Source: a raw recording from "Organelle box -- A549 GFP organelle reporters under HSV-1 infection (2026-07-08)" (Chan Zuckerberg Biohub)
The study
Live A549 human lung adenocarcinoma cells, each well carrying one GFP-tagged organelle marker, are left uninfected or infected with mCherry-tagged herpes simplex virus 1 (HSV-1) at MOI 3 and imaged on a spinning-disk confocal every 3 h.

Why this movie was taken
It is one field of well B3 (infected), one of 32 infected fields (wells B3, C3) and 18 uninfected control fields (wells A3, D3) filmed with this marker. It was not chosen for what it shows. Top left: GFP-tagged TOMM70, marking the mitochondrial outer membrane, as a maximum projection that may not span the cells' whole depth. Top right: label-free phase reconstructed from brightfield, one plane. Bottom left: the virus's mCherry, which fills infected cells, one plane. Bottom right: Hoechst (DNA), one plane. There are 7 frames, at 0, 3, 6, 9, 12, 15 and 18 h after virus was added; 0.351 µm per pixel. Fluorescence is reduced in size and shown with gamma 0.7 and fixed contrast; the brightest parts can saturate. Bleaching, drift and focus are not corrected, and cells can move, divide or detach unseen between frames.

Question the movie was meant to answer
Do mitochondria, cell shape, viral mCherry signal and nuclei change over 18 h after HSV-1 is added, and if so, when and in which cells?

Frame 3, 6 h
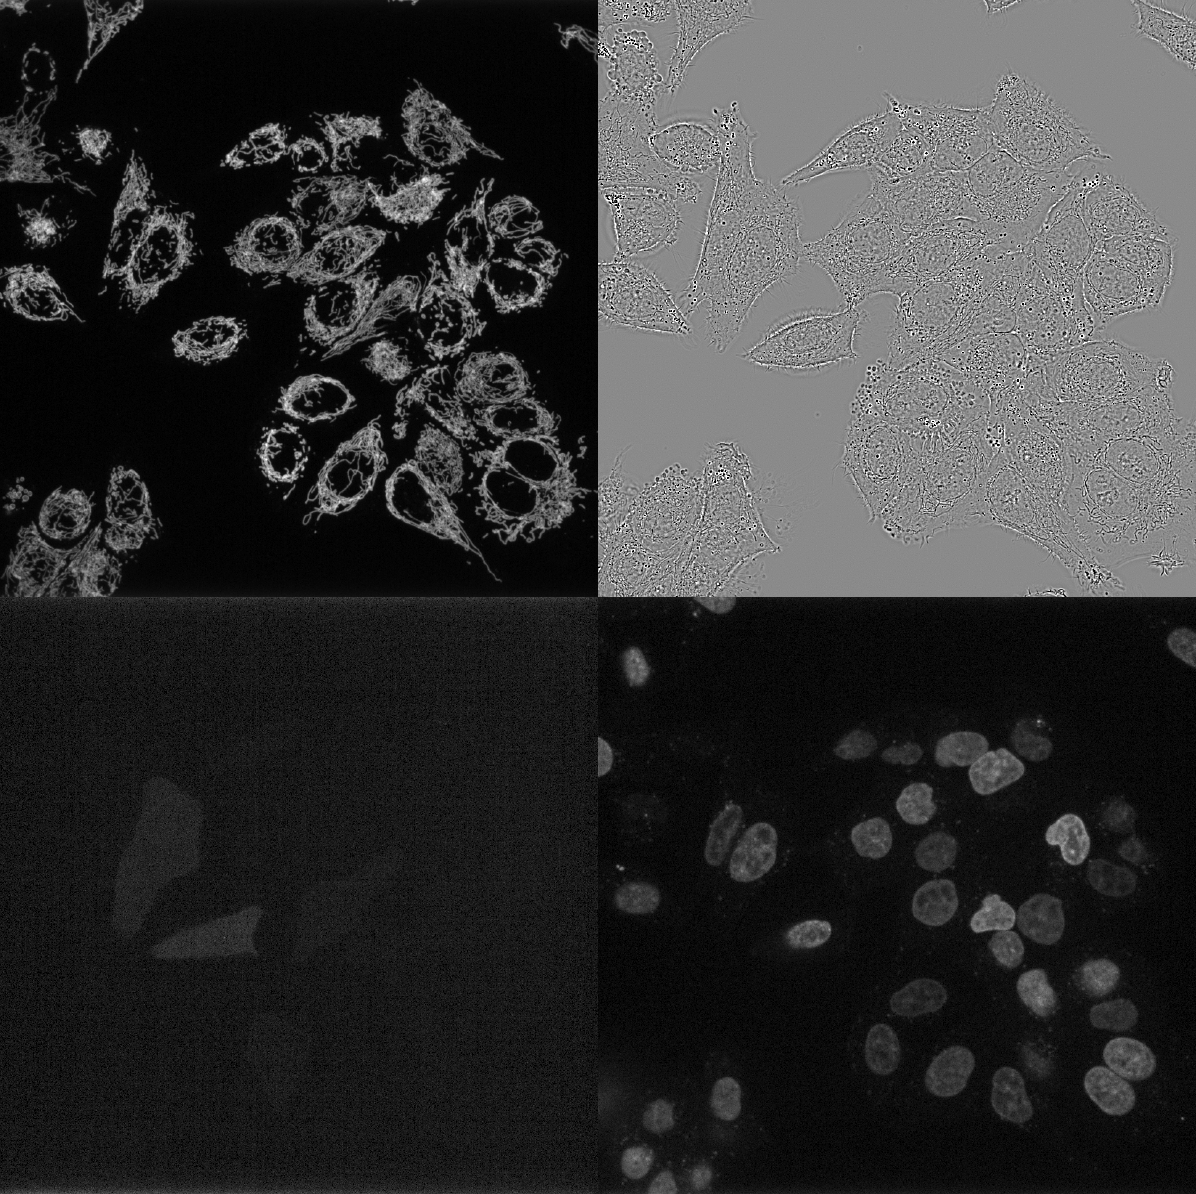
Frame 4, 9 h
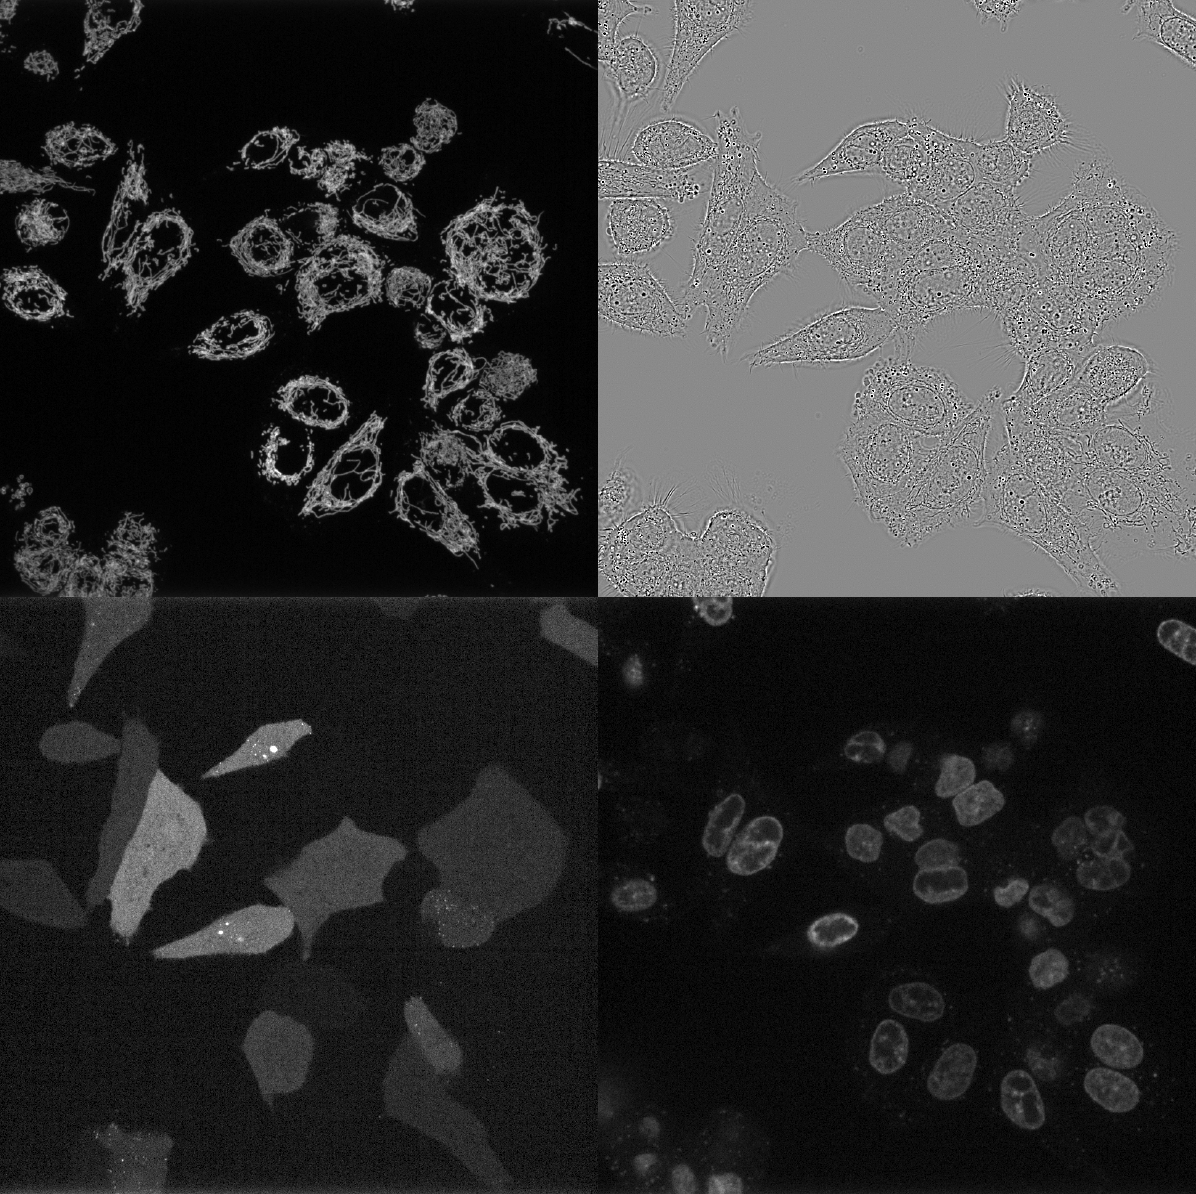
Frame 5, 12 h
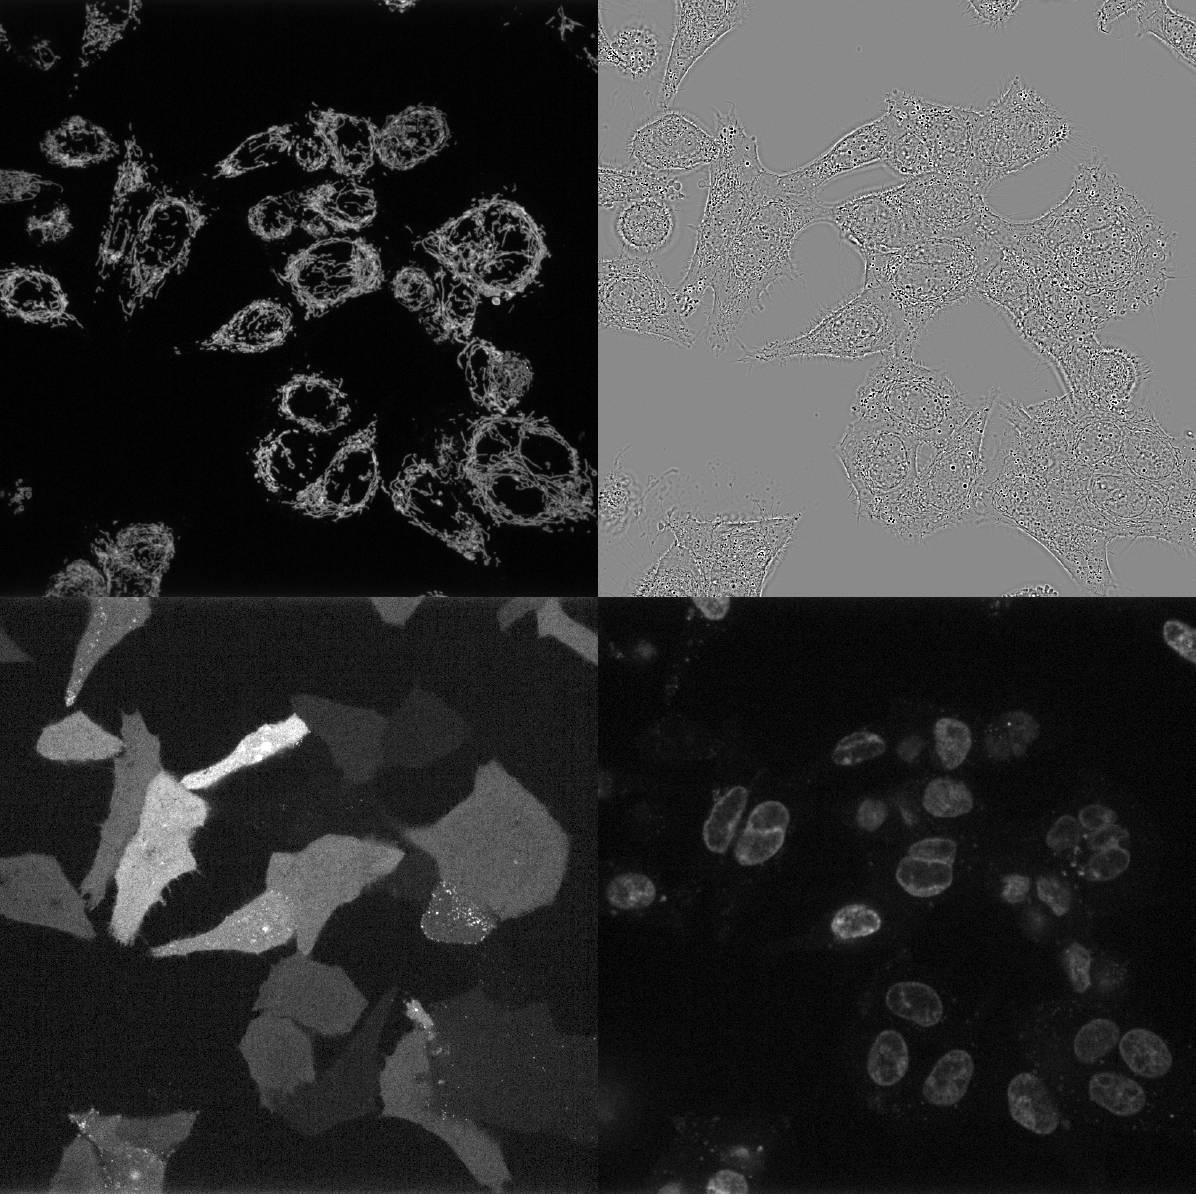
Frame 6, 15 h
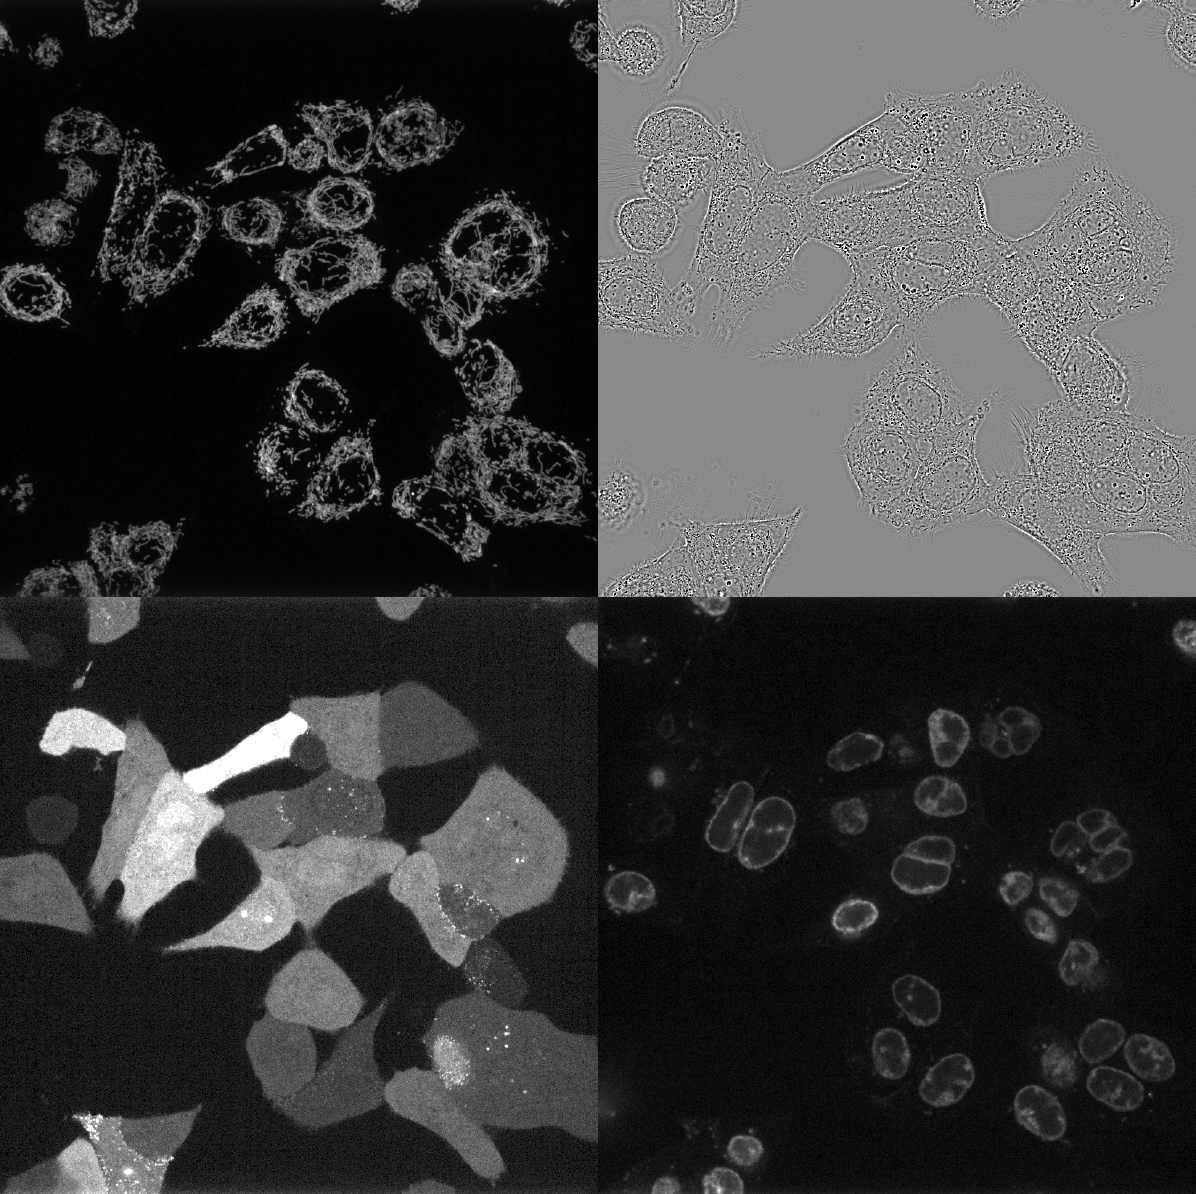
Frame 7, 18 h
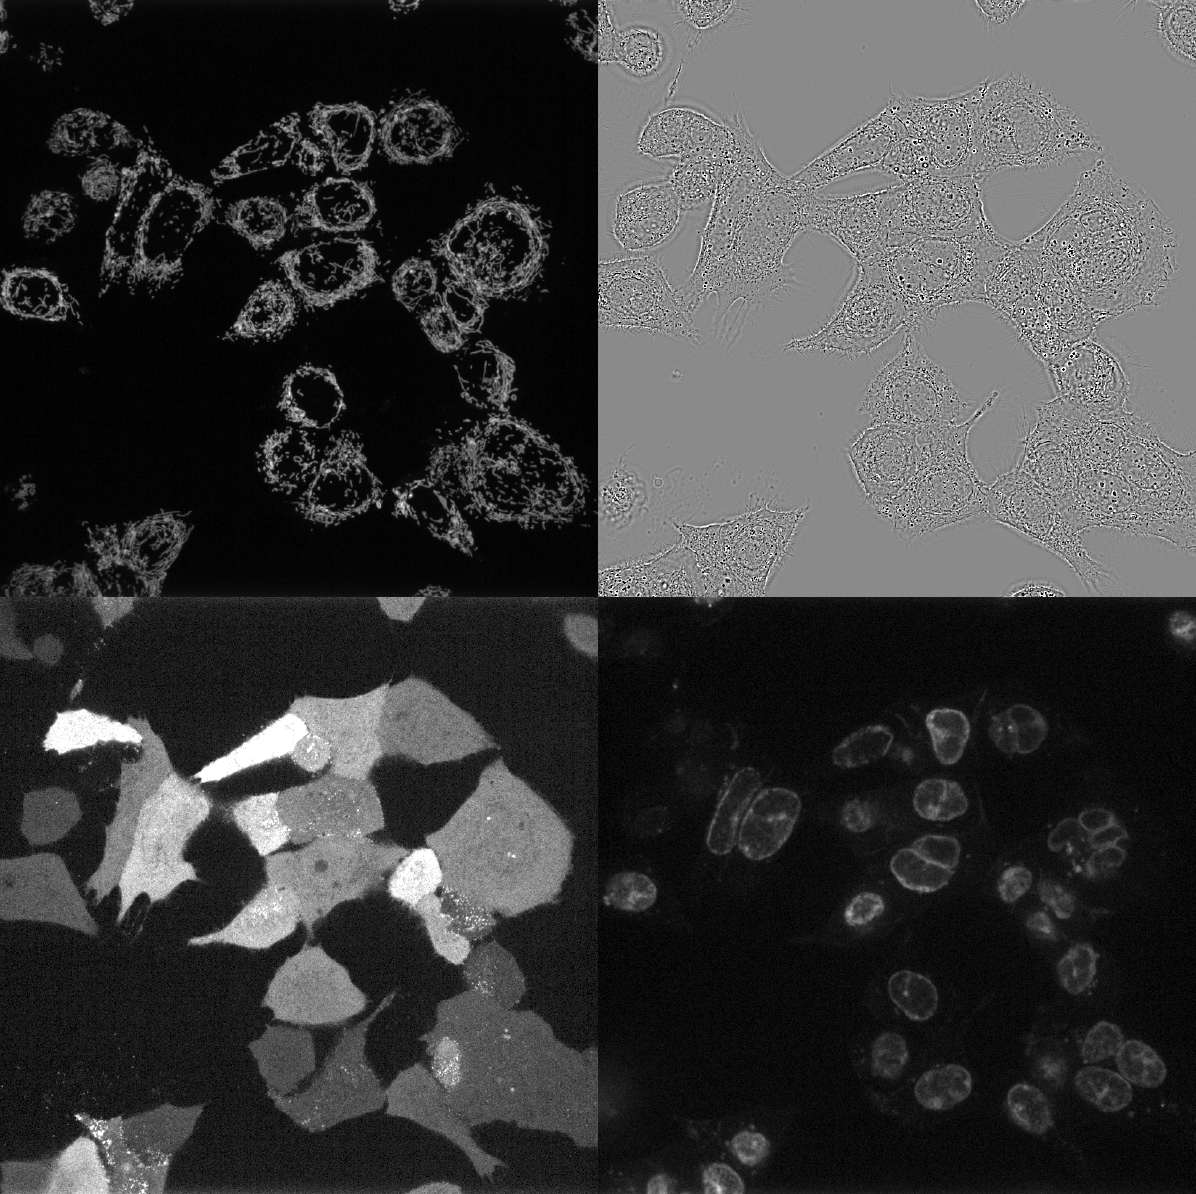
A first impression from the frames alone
Several nuclei cluster inside one shared mitochondrial ring after probable cell fusion. Seen: by 9 h the borders between cells are gone, several nuclei with Hoechst rims sit in a tight rosette, and one mitochondrial network encircles them; mCherry is even across the cell. The arrangement lasts to 18 h. Known: HSV-1 glycoproteins can fuse cells, and microtubules position nuclei and mitochondria. Inference: the fused cells may pool their microtubule organising centres, so their organelles reorganise around a common centre rather than staying as separate domains. Which cells joined, and how, happened between 6 and 9 h and was not filmed.

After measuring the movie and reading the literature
Herpes-infected cells merge and their nuclei bunch up
In a herpes-infected culture, neighbouring human lung cells appear to merge between two images taken three hours apart, and their nuclei then lie close together inside one shared shell of mitochondria, for reasons this movie cannot show.

What cannot be tested comes first: there is no membrane, tubulin or centrosome label, so fusion is inferred and its mechanism untested.

The arrangement itself is real. At the outer right of the island four nuclei at 6 h each sit in a separate mitochondrial shell, with phase seams between cells. By 9 h the seams are gone, at least four nuclei form a horseshoe and one outer shell surrounds them. Viral mCherry is even as soon as it appears (ratio 1.12), while unfused touching pairs differ 2.9-fold or more at that time. Fusion between 6 and 9 h is the best reading. Later evenness proves nothing, because an unfused pair also became even by 12 h. Earlier frames suggest which cells joined: a group of three at 0 h, one of which probably divided.

Of seven candidate events picked by eye in three infected fields, five (two here, three in C3_15) had even mCherry at 9 h, and in all five the nuclei were closer at 9 h than at 6 h. That is five selected events in two fields of two wells. Neither uninfected movie opened showed it, and uninfected pairs rarely closed so fast (7 of 345).

Several results go against a general rule. One C3_7 pair with even mCherry moved apart, 19 to 25 µm. Main C widened before closing, and its mCherry was uneven. B3_5's pair closed before its mCherry was even. Unselected tracking and field-wide spacing showed no clear infected excess. In the main cell the nuclei were already a tight group at 0 h. Passive packing therefore remains nearly as likely as active gathering.

The shared ring is less special than it looks. Single nuclei here have shells from 0 h, and an automatic ring score showed no infection effect. At 9 h mitochondria still cover the centre, which clears only partly by 18 h. The GFP projection cannot tell 'between' from 'above' nuclei; it could not have produced the single-plane phase and mCherry results.

Pooled organising centres are a guess. A pocket of mitochondria and Hoechst-bright puncta at the horseshoe's mouth would fit, but ICP0 is reported to disperse microtubules.

The record has no paper. The nearest paper opened describes ring-like nuclei in poxvirus syncytia; HSV-1 syncytia and perinuclear mitochondria are also known. What is left is the live merging of mitochondrial shells. Filming membrane, tubulin and centrosomes every few minutes from 6 to 9 h would decide.

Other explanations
1. Pre-existing closeness plus passive packing of fused cytoplasm (about 40%). For: nuclei in main A were a tight group at 0 h; C3_15 L nuclei were 13.4 µm apart at 0 h and 22.0 at 6 h without fusion. Against: further closing in 5 of 5 events that pass the mCherry test. Not excluded.
2. The mitochondrial ring is the ordinary perinuclear shell, scaled up (about 65% for the ring). For: single nuclei are ringed at 0 h and the ring score shows no infection effect; HSV-1 moves mitochondria perinuclearly in single cells.
3. Stacked or tightly apposed unfused cells with matching virus levels (about 9%). For: matched levels do occur in an unfused pair by 12 h; no membrane label; phase, mCherry and DNA are single planes. Against: in main A seams vanish and mCherry is even already at 9 h.
4. Failed division (about 3%): four separate shells at 6 h speak against it.
5. Projection, scaling or excerpting. The GFP maximum projection can make mitochondria above or below nuclei look 'inside' or 'between' them and could make overlapping shells look joined; it cannot erase single-plane phase seams or even out single-plane mCherry. Scaling is fixed and intensities were linearised. The 3 h gap hides fusion itself. No averaging was applied beyond light smoothing in my measurements.

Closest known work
Nearest: PMC2760862 (opened passages): ectromelia virus syncytia with few to tens of nuclei, often in a ring. Same: virus-fused cells with ring-like nuclear arrangement. Differs: poxvirus, fixed cells, no mitochondria; nocodazole blocked fusion itself.
PMC11045090 (opened passages): HSV-1 moves mitochondria to the perinuclear area by 8-12 h; passages read do not treat syncytia.
PMC12499918 (opened passages): HSV-1 syncytia in Vero cells, nuclei per syncytium, mutants differing in entry- or egress-time fusion; passages read say nothing on nuclear arrangement or mitochondria.
PMC2882321 (opened passages): ICP0 dismantles microtubules; bears against the proposed mechanism.
PMC2788420 (opened passages): fusion with myoblasts, centrosome proteins bind nuclei; no virus.
PMC10507024 (opened passages): SARS-CoV-2 spike fusion in 4D; nuclear position not addressed in passages read.
What is left as new: live sequence of separate mitochondrial shells becoming one around gathered nuclei in HSV-1 fused cells, not found in these searches. Microtubule-driven nuclear clustering in other virus syncytia is remembered, not found.

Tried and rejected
- Phase seam height along lines between nuclei: missed seams visible by eye and did not separate fused from unfused, so it fails its positive control; seam loss rests on viewing.
- Field-wide nearest-neighbour spacing: no infected versus uninfected difference; fused cells are few and touching nuclei are merged.
- Automatic ring score: no consistent infection effect.
- Automatic pair tracking: drops over 5 µm from 6 to 9 h in 2 of 12 main, 0 of 2 C3_15, 0 of 7 B3_5, 1 of 14 C3_7 pairs. It loses touching or fast nuclei and missed C3_15 and B3_5 events seen by eye, so this is not evidence of absence, but it gives no unselected support.
- mCherry evenness after 12 h: an unfused pair also becomes even; not used.
- Main C and B3_5 a as firm events: dropped.
- C3_7 four-nucleus group: a sharp mCherry step divides it. Its lower pair already shared mCherry at 6 h and closed, 18.9 to 13.7 µm from 9 to 12 h; its upper pair moved apart. Neither is counted, as when or whether they fused is unknown.
- D3_4 control cluster: separate shells on zoom.

